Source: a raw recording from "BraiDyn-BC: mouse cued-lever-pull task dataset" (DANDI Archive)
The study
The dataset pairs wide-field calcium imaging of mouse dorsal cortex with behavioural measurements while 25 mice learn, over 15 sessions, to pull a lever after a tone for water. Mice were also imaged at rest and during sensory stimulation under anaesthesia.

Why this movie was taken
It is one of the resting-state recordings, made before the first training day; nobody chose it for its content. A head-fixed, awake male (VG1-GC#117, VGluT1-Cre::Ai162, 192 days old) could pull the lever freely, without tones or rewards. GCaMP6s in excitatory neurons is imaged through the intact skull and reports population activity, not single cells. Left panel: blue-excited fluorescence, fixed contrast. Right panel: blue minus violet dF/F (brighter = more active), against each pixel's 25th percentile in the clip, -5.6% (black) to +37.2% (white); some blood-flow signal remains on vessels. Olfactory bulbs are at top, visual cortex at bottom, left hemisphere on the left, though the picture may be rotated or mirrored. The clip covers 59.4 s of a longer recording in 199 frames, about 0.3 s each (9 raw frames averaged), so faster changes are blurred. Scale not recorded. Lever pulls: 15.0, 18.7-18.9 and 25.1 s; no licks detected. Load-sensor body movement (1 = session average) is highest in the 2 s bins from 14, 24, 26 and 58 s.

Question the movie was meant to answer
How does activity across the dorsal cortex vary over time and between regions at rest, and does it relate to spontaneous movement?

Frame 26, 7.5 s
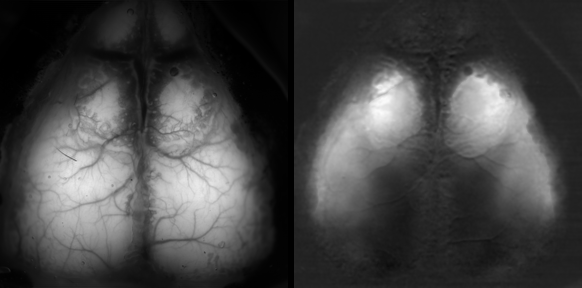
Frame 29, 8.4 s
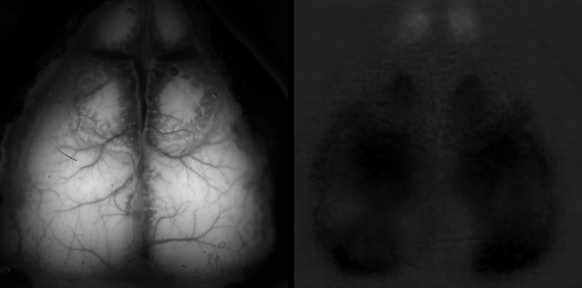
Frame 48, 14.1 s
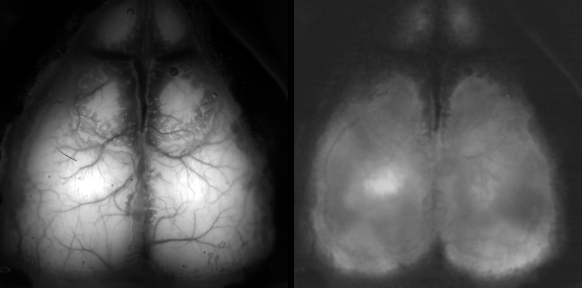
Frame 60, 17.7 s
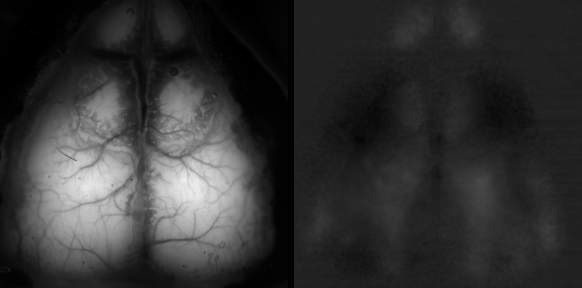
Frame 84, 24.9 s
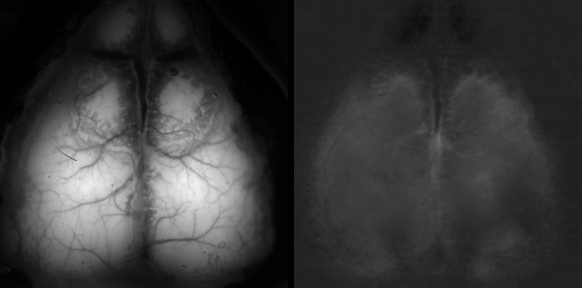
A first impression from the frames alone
Ripples from small tissue shifts accompany frontal-lateral events in low-movement periods, hinting at movement the load sensor misses. Seen: fine vessel-edge ripples are clear at 7.5, 42.3 and 54.3 s, when the frontal-lateral pattern is present and central cortex is low, and weaker ripples appear around 33.9-35.4 and 44.7 s. They are much less evident in the prolonged central activation at 57.6-59.4 s. The notes treat them only as an artefact too small to cause the signal. Inference: they could report a jaw, swallowing, sniffing or neck movement that shifts the brain without moving the body load sensor. This would favour real facial movement over spontaneous or epileptiform bursts. Small shifts may also be easier to see when the low central signal gives contrast, and the baseline alignment could matter.

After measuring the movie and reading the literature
Ripples come from motion correction, not movement
The fine ripples on blood vessels during frontal brain activity are real image shifts of one to two tenths of a pixel, but they were very probably put in by the alignment software, which mistook brightening of the front or back of the cortex for movement, so they are no evidence of a hidden jaw, sniff or neck movement.

The first reader saw fine ripples along vessels during frontal-lateral activity and suggested a jaw, sniff or neck movement missed by the load sensor. The test that would settle it, on unregistered frames with face video, could not be run, so the cause below is inferred.

The ripples are there. All 6 frontal-lateral frames checked are shifted 0.10 to 0.20 pixel along the antero-posterior axis (calibrated). But they are not specific. Of 42 strongly shifted frames, 26 go the other way, with frontal cortex quiet and posterior cortex active; the second largest shift, at 36.3 s, is one of these. This meets the reader's own refutation test.

In the main movie the shift is the same outside the brain as inside, so the brain is not sliding under the skull. The source explains how it could arise: each blue frame was rigidly registered to the mean blue image, and blue brightness carries the activity. I built frames with no motion, only a fixed image multiplied by the measured activity, and registered them by plain cross-correlation. The sign-reversed false shift predicts the measured shift in 6 of 6 movies from 4 mice, at rest and in the task: r=0.86-0.93, slope 0.91-1.13, against 0.22 or less for mismatched movies. Its sign is right in 270 of 271 frames with a large prediction. Real motion put through the same model gives the wrong sign. The delivered frames are nearly aligned by raw cross-correlation, while their vessels are not, which is what such a correction leaves behind.

Evidence against is smaller. The model leaves 13-26% of the variance unexplained. At 42.3 s, one of the reader's events, the shift exceeds the prediction by 0.05 pixel. In 3 of 6 movies the unexplained part follows the load sensor weakly (r=0.24-0.29), and the residual goes with frontal signal in one movie at r=-0.57. Shifts sit on a 0.1-pixel grid, as a search step would give, in 44 of 57 off-centre plateau frames, but only 5 of 9 and 5 of 11 in two movies. A small real movement is thus not excluded.

Averaging 9 raw frames cannot add a shift that differs between frames; registration preceded it.

The nearest paper opened shows asymmetric brain activity biasing fMRI motion estimates (PMC12247554); unfiltered one-photon frames are known to register poorly (PMC9265215). Only the instance is new. The ripples therefore say nothing for or against facial movement versus spontaneous or epileptiform bursts. High-passed registration reads no motion in motion-free frames and recovers the vessel shift, so it should avoid the bias; that was not tried on unregistered data.

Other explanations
1. Jaw, swallow, sniff or neck movement moving brain under the skull (about 2%). For: ripples occur at low load-sensor readings; residual of 0.051 px at 42.3 s. Against: the shift includes the region outside the brain (main movie), its sign is set by where activity is in 270 of 271 frames, and real motion would give the wrong sign in the model.
2. Whole-head or camera movement left after registration (about 5%, most likely as a minor addition). For: rigid over the frame; |dy| versus load r=0.69 and 0.74 in 1013 and 0913, and weak |residual|-load r of 0.24-0.29 in 3 of 6 movies. Against: frames are already aligned by raw cross-correlation, so left-over motion would have been removed; |dy| versus load is -0.11 to 0.33 in the other 4 movies.
3. Display contrast: ripples are easier to see over a dark central signal. Partly true in the right panel (ripple coefficient only 0.06 of the shift, r=0.58), but the shift is measured in the left panel.
4. Baseline alignment (the reader's caution): moves the zero level, as in 0732 (-0.066/+0.034), but does not create frame-to-frame shifts.
5. Haemodynamic change of vessel contrast: fitted as a separate term; would not shift the region outside the brain.
6. Our clip making: averaging 9 raw frames, 8-bit coding, smoothing and a percentile baseline could blur or hide shifts but act equally on every frame and cannot add a shift that differs between frames. Registration came before the clip. Whether downsampling before registration matters is unknown.

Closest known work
Nearest: PMC12247554 (opened, passages): resting-state global brain activity biases fMRI motion estimates through anterior-posterior and superior-inferior asymmetry of the activity; it cites Freire & Mangin 2001 and Freire et al. 2002 for task fMRI (not opened). Same: activity mistaken for rigid motion along the asymmetric axis. Differs: human BOLD, biased regressors; here one-photon wide-field GCaMP in mice, with residual shifts left in the delivered images. What is left as new is only this instance, in this dataset.
PMC9265215 (opened, passages): one-photon miniscope registration is less accurate on raw than on high-passed frames (deviations up to 1.2 versus 0.1 px) because blurred background broadens the correlation peak. Same: raw one-photon intensity misleads registration. Differs: no activity-driven, pattern-signed bias in the passages read.
PMC9518861 (abstract only): motion causing false activity in two-channel imaging, the opposite direction.

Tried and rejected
Re-rounded injection test rejected because double rounding creates a dead zone, replaced by float injection. A first prediction from the low-passed blue ratio gave r=0.86-0.95 but could share motion with the measurement, so it was replaced by blue-minus-violet, then tested for circularity. Quantising the prediction did not improve r except in 0913, perhaps because each frame averages 9 separately rounded shifts. The first plateau test counted central-level frames and was replaced by the off-centre count, 44 of 57. Respiration, face video, raw frame rate and unregistered frames were not available. Violet alone is not shown, and since blue's vector was applied to violet it could not separate the explanations.

